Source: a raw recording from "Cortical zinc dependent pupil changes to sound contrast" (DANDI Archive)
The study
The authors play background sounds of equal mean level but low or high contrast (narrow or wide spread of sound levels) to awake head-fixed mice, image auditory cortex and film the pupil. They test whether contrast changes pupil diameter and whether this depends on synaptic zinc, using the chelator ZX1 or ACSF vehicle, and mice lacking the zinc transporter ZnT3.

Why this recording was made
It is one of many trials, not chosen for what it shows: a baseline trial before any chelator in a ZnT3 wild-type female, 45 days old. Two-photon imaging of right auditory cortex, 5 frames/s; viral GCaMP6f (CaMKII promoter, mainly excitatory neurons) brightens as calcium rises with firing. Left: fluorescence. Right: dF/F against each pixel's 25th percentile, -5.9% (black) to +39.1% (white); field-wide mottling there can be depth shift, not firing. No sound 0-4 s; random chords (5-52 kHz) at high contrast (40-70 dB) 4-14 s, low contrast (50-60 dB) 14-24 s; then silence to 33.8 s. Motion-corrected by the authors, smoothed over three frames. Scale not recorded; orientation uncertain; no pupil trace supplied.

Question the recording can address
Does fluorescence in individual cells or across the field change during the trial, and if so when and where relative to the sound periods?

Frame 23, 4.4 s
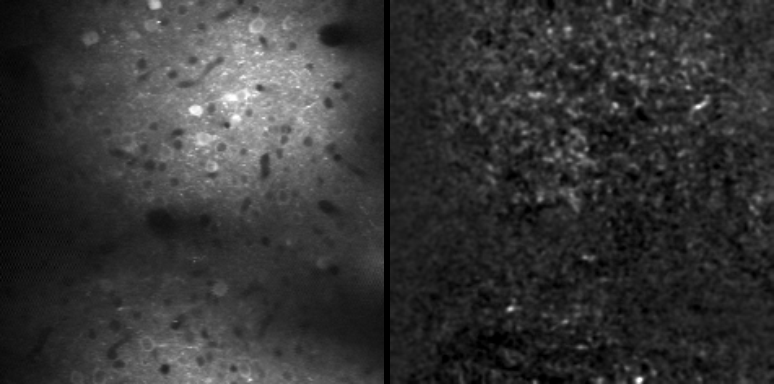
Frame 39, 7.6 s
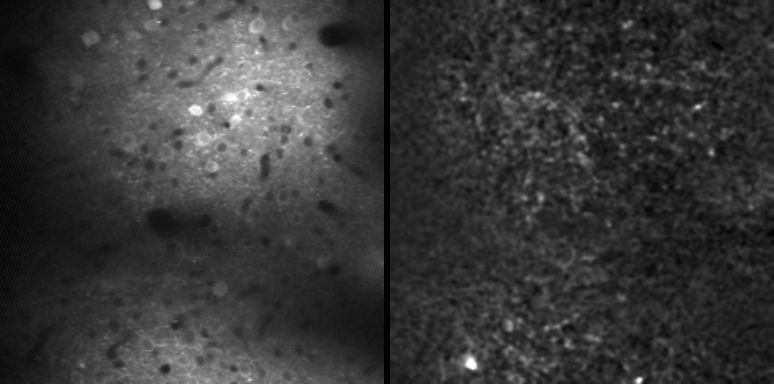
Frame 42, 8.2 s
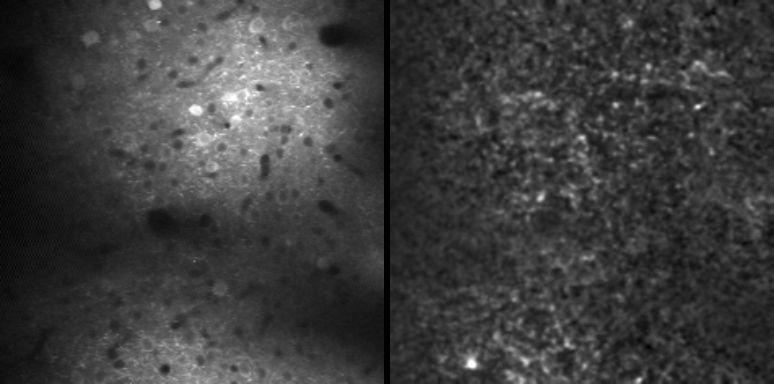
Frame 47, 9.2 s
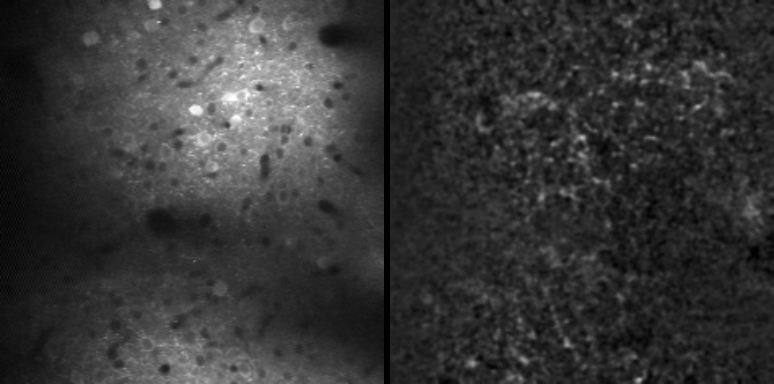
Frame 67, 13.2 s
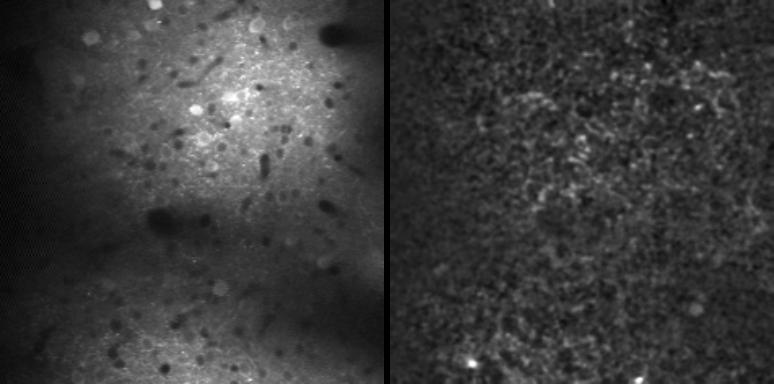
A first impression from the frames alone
The tissue jumps at sound onset and stays near a recurring displaced position until shortly after the sound ends. Between about 3.8 and 4.4 s ring-shaped somata lose their outlines while fine processes sharpen. The same winding process, arc and patches then return repeatedly at about 8, 13-17 and 22-24 s, weaken near 11-12 and 21 s, and fade by about 24.8 s as the somata become crisp again. A brief startle twitch should relax quickly. A displacement that keeps returning to the same plane for about 20 s suggests a held posture, sustained arousal or muscle tone, or a change in blood volume that shifts the brain. If general, such a shift could imitate a contrast effect on fluorescence. Its cause is inferred: no motion or pupil trace is supplied.

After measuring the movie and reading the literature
Sound brightens fine processes; large depth jump unsupported
In this one trial a recurring pattern of fine nerve processes brightened when sound started and faded after it stopped, while most structures seen before the sound stayed in view, which fits calcium activity better than a large shift of the brain in depth, although a small shift cannot be ruled out.

No direct measurement of depth is possible in this movie: there is no z-stack, inert marker or behaviour trace. What follows is an indirect test on one trial of one animal.

The timing reported by the first reader is real. A spatial pattern defined from late sound switches on between 4.0 and 4.6 s, the largest jump of 158, and a pattern from early sound falls most steeply at offset. It swells at 8 s, from 13.0 s (a second before the contrast switch) and at 22-24 s. Recovery is partial.

A large change of plane should replace pre-existing structure. Instead, pre-sound fine texture keeps a slope of at least 0.9 in 30 of 36 tiles at onset and 27 of 36 at 13.6-18 s, while texture variance rises in 34 and 35 of 36. Before background subtraction 14-56% of pixels brighten and under 1% dim. Somata brighten less than their surrounds, which accounts for at least part of their fading outlines. The test does respond to displacement: slopes fall below 0.8 in 32 of 33 tiles of rec_16124279 and 37 of 37 of rec_16124277, and in the latter cells and vessels are seen to be replaced.

Several results cut the other way. The brightest pre-sound texture loses 8-14% of its contrast. After local-mean subtraction, gains and losses are nearly equal late in the sound. The late silence fits the pre-sound plane less well than the sound does (20 of 36 tiles), so drift exists. A synthetic 10% swap escapes the test, and some windows of the moving rec_16124272 pass it. A small depth shift therefore remains possible.

Processing: the authors' motion correction can hide lateral shifts and blur texture; the 1-2-1 smoothing leaks one frame, so onset latency is uncertain by 0.2 s; the change panel was not used; saturation is 0.013%. The held-out projections are mine and favour sound-versus-silence contrast, though onset and offset frames were excluded. None of these is known to make a step timed to sound.

Two other animals show the sound-locked step (2 of 5); texture retention is good in rec_16124260 and only moderate in rec_16124265. None of five shows a large shift that starts with sound and returns afterwards.

I commit, at about 75%, to neuropil calcium activity; its driver (sound, movement or arousal) is untested. Axial motion imitating activity is published (PMC7318612), as are sound-evoked responses here (PMC5876454). The source paper was not found. Nothing new is established.

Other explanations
(1) Sustained axial displacement as main cause: about 17%. For: loss of 8-14% contrast in brightest texture, balanced local changes late, incomplete return. Against: structure retained in most tiles, raw brightening in 14-56% of pixels with under 1% dimming, lower slopes in the movies with visible plane change. A small displacement added to activity is not excluded. 
(2) Blood-volume change moving or shading tissue: about 4%. For: slow drift, partial recovery. Against: the step is done about 0.6 s after onset, faster than usual haemodynamics (established knowledge); dark-profile area changes only 4-13%. Vessel diameters were not measured. 
(3) Movement- or arousal-linked activity versus direct auditory drive: both lie inside the leading explanation and cannot be separated here; the 8 and 13 s rises favour some contribution that is not locked to the stimulus. 
(4) Processing artefact or noise: about 4%; see full report.

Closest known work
Nearest opened: PMC7318612 (passages): axial shifts of several microns in running mice alter bouton brightness and mimic activity. Same: the confound at issue. Differs: visual cortex, locomotion, a vessel dye measures depth. 
PMC5876454 (opened passages): sound-evoked GCaMP responses in awake mouse auditory cortex. Same: the response. Differs: tones, GCaMP6s under synapsin for the widefield data, no depth-versus-activity test. 
PMC12119086 (opened passages): GFP brightness changes from haemodynamics; x-y brain motion detectable only at locomotion onset; data with visible z-motion excluded. 
PMC13326863 (opened passages): sounds evoke whisks, body twitches and pupil dilation; no focal-shift measurement in the passages read. 
PMC6230796 (opened passages): contrast gain control in mouse auditory cortex by electrophysiology. 
PMC9905016 (abstract only): sound-evoked visual-cortex activity explained by small body movements. 
What is left as new: nothing established; only the single-trial texture comparison.

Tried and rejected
Dark-profile correlation alone: not decisive, since slow drift in rec_16124277 gives a similar dark/neuropil pair (0.93/0.57). Variance gain alone: not diagnostic (rec_16124279, 1.68). Skew of change (+1.5 at onset, falling to 0.85-0.99 late): not robust late in the trial, replaced by raw and background-subtracted counts. Slope alone: within the moving rec_16124272 some windows still give 0.93-0.98, so a high slope does not prove a fixed plane. Phase-correlation shifts: no matching lateral step. PCA mixes activity and drift; held-out maps used instead. First script failed and was rerun; one search refused.

